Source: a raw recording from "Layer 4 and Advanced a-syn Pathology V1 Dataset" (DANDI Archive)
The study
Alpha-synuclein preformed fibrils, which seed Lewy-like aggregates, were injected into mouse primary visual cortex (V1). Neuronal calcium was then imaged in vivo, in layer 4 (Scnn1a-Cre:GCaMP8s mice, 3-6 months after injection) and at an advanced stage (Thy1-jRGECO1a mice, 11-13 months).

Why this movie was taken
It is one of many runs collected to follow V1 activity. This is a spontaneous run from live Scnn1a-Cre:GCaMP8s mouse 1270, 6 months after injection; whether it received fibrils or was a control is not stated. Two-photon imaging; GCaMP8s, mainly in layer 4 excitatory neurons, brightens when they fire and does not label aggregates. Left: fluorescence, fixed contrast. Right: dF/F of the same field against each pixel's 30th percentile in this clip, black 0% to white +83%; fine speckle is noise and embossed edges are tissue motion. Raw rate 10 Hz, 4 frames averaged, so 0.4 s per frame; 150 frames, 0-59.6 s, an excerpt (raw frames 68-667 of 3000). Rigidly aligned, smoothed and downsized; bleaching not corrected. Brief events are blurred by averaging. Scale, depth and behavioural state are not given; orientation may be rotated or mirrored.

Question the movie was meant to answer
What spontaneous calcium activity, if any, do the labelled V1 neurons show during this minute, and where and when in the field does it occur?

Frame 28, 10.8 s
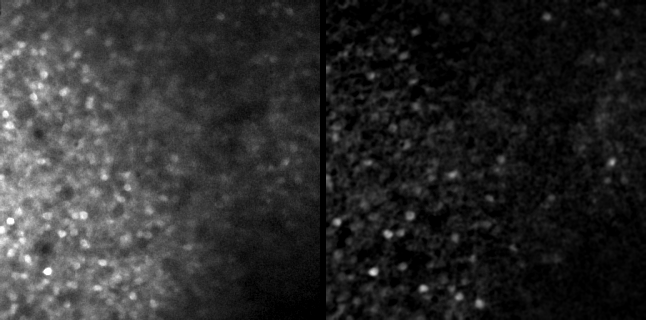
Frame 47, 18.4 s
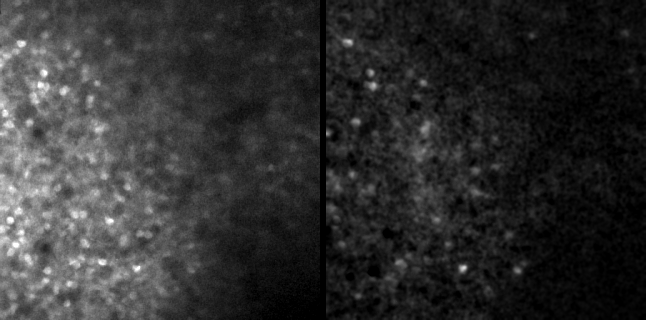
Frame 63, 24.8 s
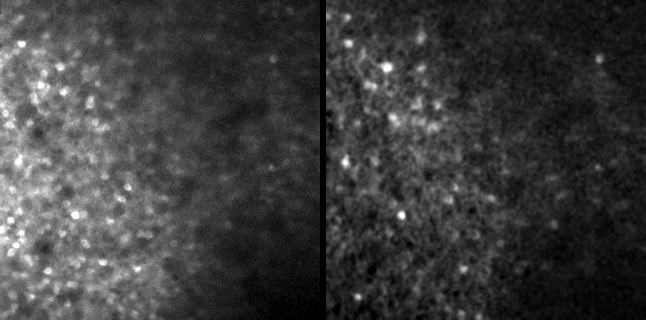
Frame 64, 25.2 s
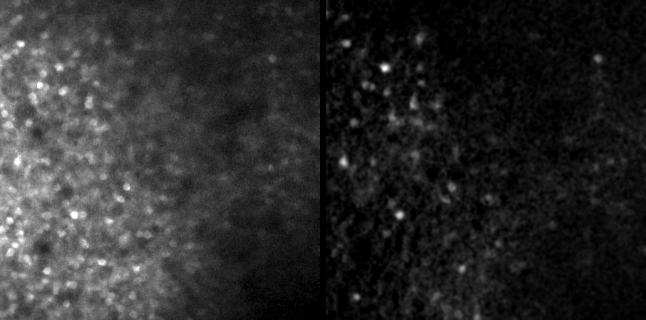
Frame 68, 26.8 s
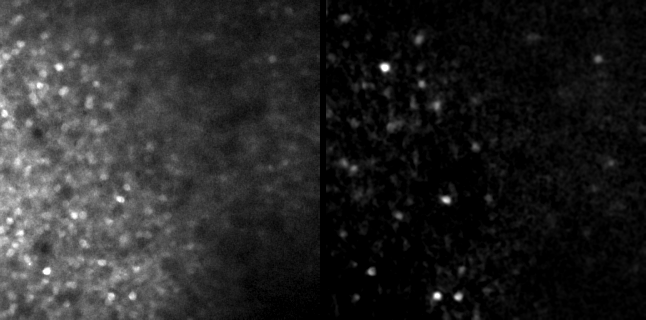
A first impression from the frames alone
A layer 4 cell dark during broad recruitment and bright outside it: possible anti-phase or suppressed neuron. Seen in frames: at one matched position, a soma-sized spot is clearly below its own baseline at 6.8, 8.4 and 10.0 s, and again at 27.2, 34.8 and 35.2 s, when the haze is high and other cells are active. The same spot is above baseline at 13.6 s in the lull, and strongly so at 43.2-50.8 s. It takes part in the 44-45.6 s recruitment, so the opposition is not absolute. Inference: the cell may belong to a competing ensemble or be inhibited when its neighbours fire. A simpler reading is that frequent firing raised its 30th-percentile baseline, so ordinary silence looks dark. The notes treated dark spots only as quiet cells and did not link this one to a later strongly active cell.

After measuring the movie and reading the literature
One visual neuron quiet while neighbours were active
One cell in mouse visual cortex grew quieter during the first big burst around it and fired strongly later, but its activity fell in only about half of the bursts in this minute, so it cannot be called opposed to its neighbours, and part of its dark look is brighter glow around it.

The tests that would settle this, a full 3000-frame correlation and onset timing at 10 Hz, could not be run. What follows concerns one cell of 281 in one minute.

The first reader was right that one soma links the dark and bright spots: dark minimum and bright peak lie one pixel apart at (109,221-222), with sub-pixel registration.

Its darkness has two parts. In the six named frames its raw fluorescence is +7 to -6% of baseline while the surround is 13-22% brighter. A cell with unchanged calcium would also look dark, accounting for 48-93% of the deficit at a low neuropil weight and 26-53% at a high one. The remainder is real: after subtraction the cell is below its own baseline in 5 or 6 of the 6 frames. Between 5.2 and 10 s it lost signal while the ring stayed high, and it recovered at 12-13.6 s. That dip is the deepest of 281 cells at every weight. So the cell did become quieter during the largest recruitment. Whether it was inhibited or simply stopped firing is untested.

Opposition as a rule is not supported. Over population episodes found by a peak rule, the cell falls in 6 of 12, 7 of 12 and 4 of 8 at weights 0.66, 0.7 and 1.0; it rises strongly in those peaking near 41 and 44 s. At weight 1.14 it falls in 3 of 3, against me. Its population correlation ranks 1-3 of 281 and, at weight 1 or fitted, beats circular shifts; at 0.7 it does not (p 0.16), and after 38 s it is positive. One cell of 281 at p < 0.01 is not an excess, and this one was picked by eye. My test finds a 100-unit suppression in 17-18 of 21 plants but a 50-unit one in 6 of 21, so weak opposition remains possible.

Somata that are dark at one time and bright at another number 5 of 281 here and 15 of 1,233 in the other five movies, at least two in each. The display contributes: each pixel's 30th percentile is the reference, the panel clips at zero, and the bright phase is saturated. The one-minute excerpt limits the number of episodes, and 0.4 s averaging hides onset order.

The record does not discuss this and no source paper was found. The nearest known result is PMC9512619: 21.3% of visual cortical neurons, in a survey including Scnn1a layer 4, are depressed during spontaneous fidgets. V1 'offsembles' are similar under stimulation (PMC11015011). Nothing here can be tied to synuclein. I judge it surround contrast plus one real silent spell of ordinary kind (about 70%), with true suppression about 20%.

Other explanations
Genuine suppression or consistent anti-phase coupling: about 20%. For: the 'against' list above; decline at 5.2-10.4 s (0.33-0.35/s) faster than two slow declines (about 0.1/s). Against: falls in 6/12, 7/12, 4/8 episodes; another decline was faster at weight 0.66 (0.61/s); no inhibition measured.
Competing ensemble: about 5%, overlapping. For: the soma at (15,245) follows it (r 0.85; rolled-null 95th percentile 0.78), and is second deepest at 8.4-10 s by ratio; it is also one of the five dark-and-bright somata. Against: post hoc, one minute, shared late burst.
Firing raised the 30th-percentile baseline (the reader's own alternative): contributes. Own-signal 30th percentile 490 against 5th percentile 360 at weight 1. It cannot make the fall from 5 to 10 s.
Over-subtraction of haze: may create much of the negative correlation at weights of 1 or more; it cannot make the raw fall of 1344 to 1093.
Lateral motion: under 3% (shift correlations within 0.05). Axial motion and an overlapping cell in depth are untested.

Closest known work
Nearest: PMC9512619 (opened, passages): mouse visual cortex two-photon imaging including Scnn1a layer 4; 21.3% of neurons 'depressed' when spontaneous fidgets activate others. Same: excitatory cells falling as others rise. Differs: behaviour tracked, many trials, 20,253 neurons, GCaMP6f, not a fibril study. Left as new here: nothing established, only one cell in one minute.
PMC11015011 (opened, passages): V1 'offsemble' neurons inactivated during ensemble events, with faster calcium decay. Differs: driven by gratings, statistically tested.
PMC7224697 (opened, passages): population coupling, cites Okun et al. 2015 'soloists' and 'choristers'. Differs: modelling and plasticity.
PMC5823956 (opened, passages): neuropil subtraction can give negative transients; a related artefact.
PMC8643497 (opened, passages): fibril-seeded mice, S1 layer 2/3, raised spontaneous activity and whisking synchrony. Differs: passages read do not report suppressed single cells.
PMC13171287 and PMC8376248: search results only, not opened.

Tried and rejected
Circular-shift p depends on neuropil weight: 0.16 (0.7), about 0 (fitted), about 0 (1.0), 0.11 after detrending at 1.0. Active-count test r -0.31, p 0.06. Soma/ring ratio r -0.06, p 0.47, rank 24 of 123, but -0.44 when 43-53 s is omitted, against my reading. The ratio is a poor test anyway: a planted constant cell gives -0.90 against the ring, so I dropped it. I also dropped the comparison of the real cell (-0.08) with planted constant (-0.27) and suppressed (-0.66 to -0.82) cells in a check, because those plants lacked ordinary own activity; a check replaces it. Corrected: only the grating run has minima clearly beyond an independent-cell null among large samples; rec_16239095 also exceeds it, with 14 active cells. The local-minimum counts in a check (152 here, 166-359 elsewhere) were not restricted to somata; a check is. A check failed on a software argument; a check reran it.
Not runnable: 10 Hz onset timing, full-run correlation, behaviour, axial motion. Four-frame averaging hides onset order; the excerpt is 600 of 3000 frames.

